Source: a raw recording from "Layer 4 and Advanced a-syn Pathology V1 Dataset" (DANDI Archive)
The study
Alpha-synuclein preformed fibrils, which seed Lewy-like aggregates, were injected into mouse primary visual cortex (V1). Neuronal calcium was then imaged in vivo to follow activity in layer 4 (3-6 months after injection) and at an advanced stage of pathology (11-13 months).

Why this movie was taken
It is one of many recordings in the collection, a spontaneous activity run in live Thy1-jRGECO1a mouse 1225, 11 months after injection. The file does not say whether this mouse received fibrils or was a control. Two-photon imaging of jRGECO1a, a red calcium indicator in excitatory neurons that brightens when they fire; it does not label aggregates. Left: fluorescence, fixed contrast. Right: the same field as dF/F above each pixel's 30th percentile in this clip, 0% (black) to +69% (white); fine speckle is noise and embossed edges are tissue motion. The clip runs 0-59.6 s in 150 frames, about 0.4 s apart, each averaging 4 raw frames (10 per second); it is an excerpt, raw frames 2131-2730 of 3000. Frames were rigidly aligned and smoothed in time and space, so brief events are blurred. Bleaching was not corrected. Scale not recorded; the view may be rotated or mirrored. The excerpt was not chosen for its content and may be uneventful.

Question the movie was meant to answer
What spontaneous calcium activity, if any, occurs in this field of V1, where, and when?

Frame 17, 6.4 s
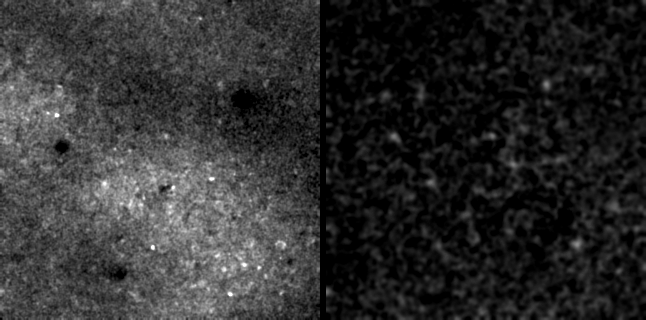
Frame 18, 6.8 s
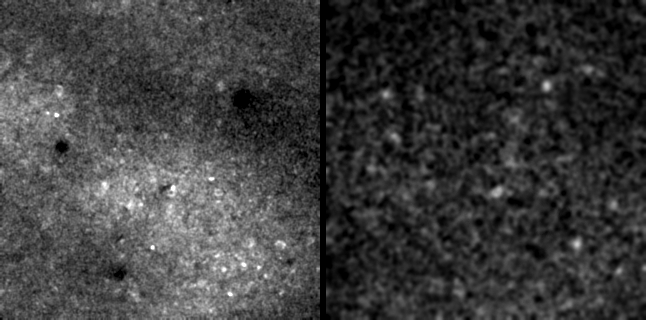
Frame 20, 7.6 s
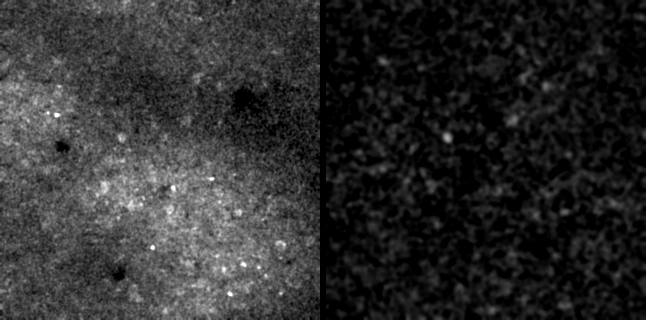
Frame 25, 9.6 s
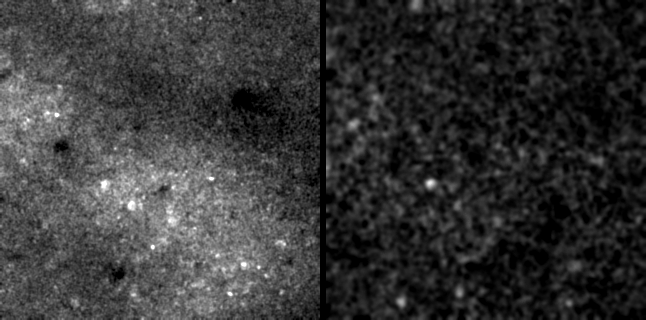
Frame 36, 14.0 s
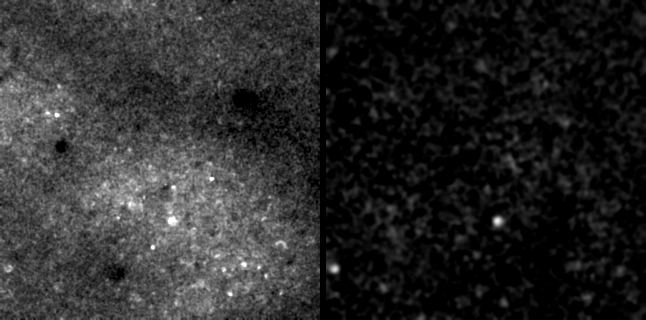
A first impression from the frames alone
One near-edge profile fires about every 4 s, then stays silent after its largest burst. Seen in frames and notes: this site peaks near 2.0, 5.6, 9.6, 18.4, 22.4 and 26.4-26.8 s. Successive gaps are about 3.6, 4.0, 8.8, 4.0 and 4.2 s, so the long gap looks like one missed beat near 14 s. The last event is the brightest and broadest. The site then fades by 28 s and is not clearly lit in any later sampled frame. Established knowledge: jRGECO1a clears within a frame here, so each peak needs fresh calcium entry. Inference: a slow intrinsic or network rhythm paces this cell, and a state change or spike-induced suppression then silences it. Rivals are coincidence in about six events, and loss of the cell from focus after the movement. Some peaks (9.6, 18.4, 26.4 s) fall near possible tissue movement. The 22.4 s peak is against a quiet field.

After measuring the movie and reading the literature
One cell's bursts stop mid-clip; no proven beat
One brain cell gave six strong bursts in the first half-minute of a one-minute clip and none in the second, but the suggested four-second beat and silencing by its largest burst are not supported, and the cause of the silence is untested.

What decides the mechanism could not be tested: the full 3000-frame trace, unclipped amplitudes, behaviour, a z-stack and the mouse's treatment are all missing. What follows concerns one site in one clip.

All six reported bursts are real (prominence 0.32-0.86), well above noise, and centred on one profile to about a pixel. Half-decay in Thy1-jRGECO1a mice averages 110-180 ms, so separate peaks imply separate firing, though four-frame averaging and temporal smoothing widen each one and could merge close events.

Strong bursts then stop: 6 before 29 s, 0 after 30 s. The contrast weakens at lower thresholds, 7 v 2 and 7 v 4; later bumps are dimmer and weak at the centre, so faint firing remains possible.

The beat is not supported. The six strong events fit multiples of one period after the fact (p 0.002-0.037), which speaks for it. But the autocorrelation peak at 4 s is no higher than in a fifth of other windows, and a moderate, centred event at 16.0 s sits in the supposed gap. That event is only as prominent as two later bumps, so it weakens the rhythm rather than refuting it.

'Largest burst, then silence' is untestable. The 8-bit display clips the core at both 22 and 27 s, and contrast is higher at 22 s. Projection and display could have produced the impression of size and part of the breadth. Averaging could not have produced the dropout; per-pixel dF/F with a clip-wide baseline can hide weak late events in the right panel, so fluorescence ratios were used. The excerpt hides whether firing resumes.

Something changes across the field: the active set shifts at 22.8 s (0 of 500 nulls) and tissue moves 3-4 px at 24-28 s. Yet the site stops 6 s after that shift, and falling silent is not a group effect: 5 of 121 ROIs drop, within chance, while 16 rise, above it. Such field changes occur in 4 of 4 comparison movies. A movement or arousal cause is therefore only a suggestion. Gross loss of focus is disfavoured, since resting outline and five inactive puncta persist, but a micron-scale shift is not excluded.

The best reading is an irregularly bursting cortical neuron going quiet. Long silences occur in 3 of 4 comparison movies, and bursts among relative silence are described in awake rat cortex (PMC3693071). Nothing here bears on alpha-synuclein. No source paper was found. The finding is ordinary.

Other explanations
1. Roughly 4 s pacemaker, then silenced: about 7%. For: six strong events fit multiples of one period after the fact; weak 4.0 s acf peak. Against: unexceptional acf, moderate 16 s event, CV 0.37-0.49. Six or seven events cannot settle it; the 3000-frame test could not be run.

2. Silencing by the largest burst: about 5%. For: silence follows 26.8 s. Against: size is clipped; contrast is greater at 22 s, and firing went on after it. N is 1 shut-off.

3. Small focal shift: about 12%. For: real displacement at 24-28 s; field pattern correlation is slightly lower between halves than within them (about 0.82 v 0.84). Against: five inactive puncta keep contrast (1.97 to 2.09, 1.66 to 1.61, 1.92 to 2.00, 2.13 to 2.20, 2.13 to 2.21); resting outline matches (0.88-0.91; random sites median 0.90). A shift of about a micron is not excluded; no z-stack.

4. Chance grouping of irregular bursts, unlinked to the field change: included in the 70%, about 35%. Probability of 7 of 7 early is 0.007 for one preselected ROI, but it was chosen among 51.

5. Motion-made bright events: under 2%. Residual shift about 0.5 px at most; fixed centroids; onset shift speed 0.11-0.35 v 90th percentile 0.35, though 6 of 7 exceed the median 0.15, which is a point against full independence.

6. Alpha-synuclein effect: untestable, treatment unstated.

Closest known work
Nearest, passages opened: PMC3693071. Awake rat prefrontal pyramidal neurons show 'sparse, irregular spiking activity with bursts intermingled with episodes of relative silence' in 50-125 s recordings. Same pattern and timescale; different species, area and method. Left as new: only one more example, in mouse V1 with calcium imaging.

PMC8643497, passages opened: awake mice nine months after striatal fibrils, raised spontaneous and whisking-linked activity and synchrony in somatosensory layer 2/3. Related model; the passages read show no pacemaker or shut-off.

PMC5030095, passages opened: context-dependent running modulation of V1 cell types; the passages read show no such single-cell dropout.

PMC6181368, passages opened: Thy1-jRGECO1a mean half-decay 110-180 ms by line.

PMC8376248 and PMC11888233: search abstracts only; ensemble stability over weeks, and locomotion or rest modules in V1.

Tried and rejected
Could not be run: interval test over 3000 raw frames, unclipped amplitudes, behaviour, z-stack, treatment.
Rhythm: post-hoc fit favours the reader's six events, the acf and fuller event lists do not.
Same cell elsewhere: different fields.
Group dropout at the state change: came out negative, 5 of 121 fall, within null.
Field change-point as special to this clip: rejected, 4 of 4 comparison movies also exceed null.
Motion or gross defocus as sole cause: disfavoured.

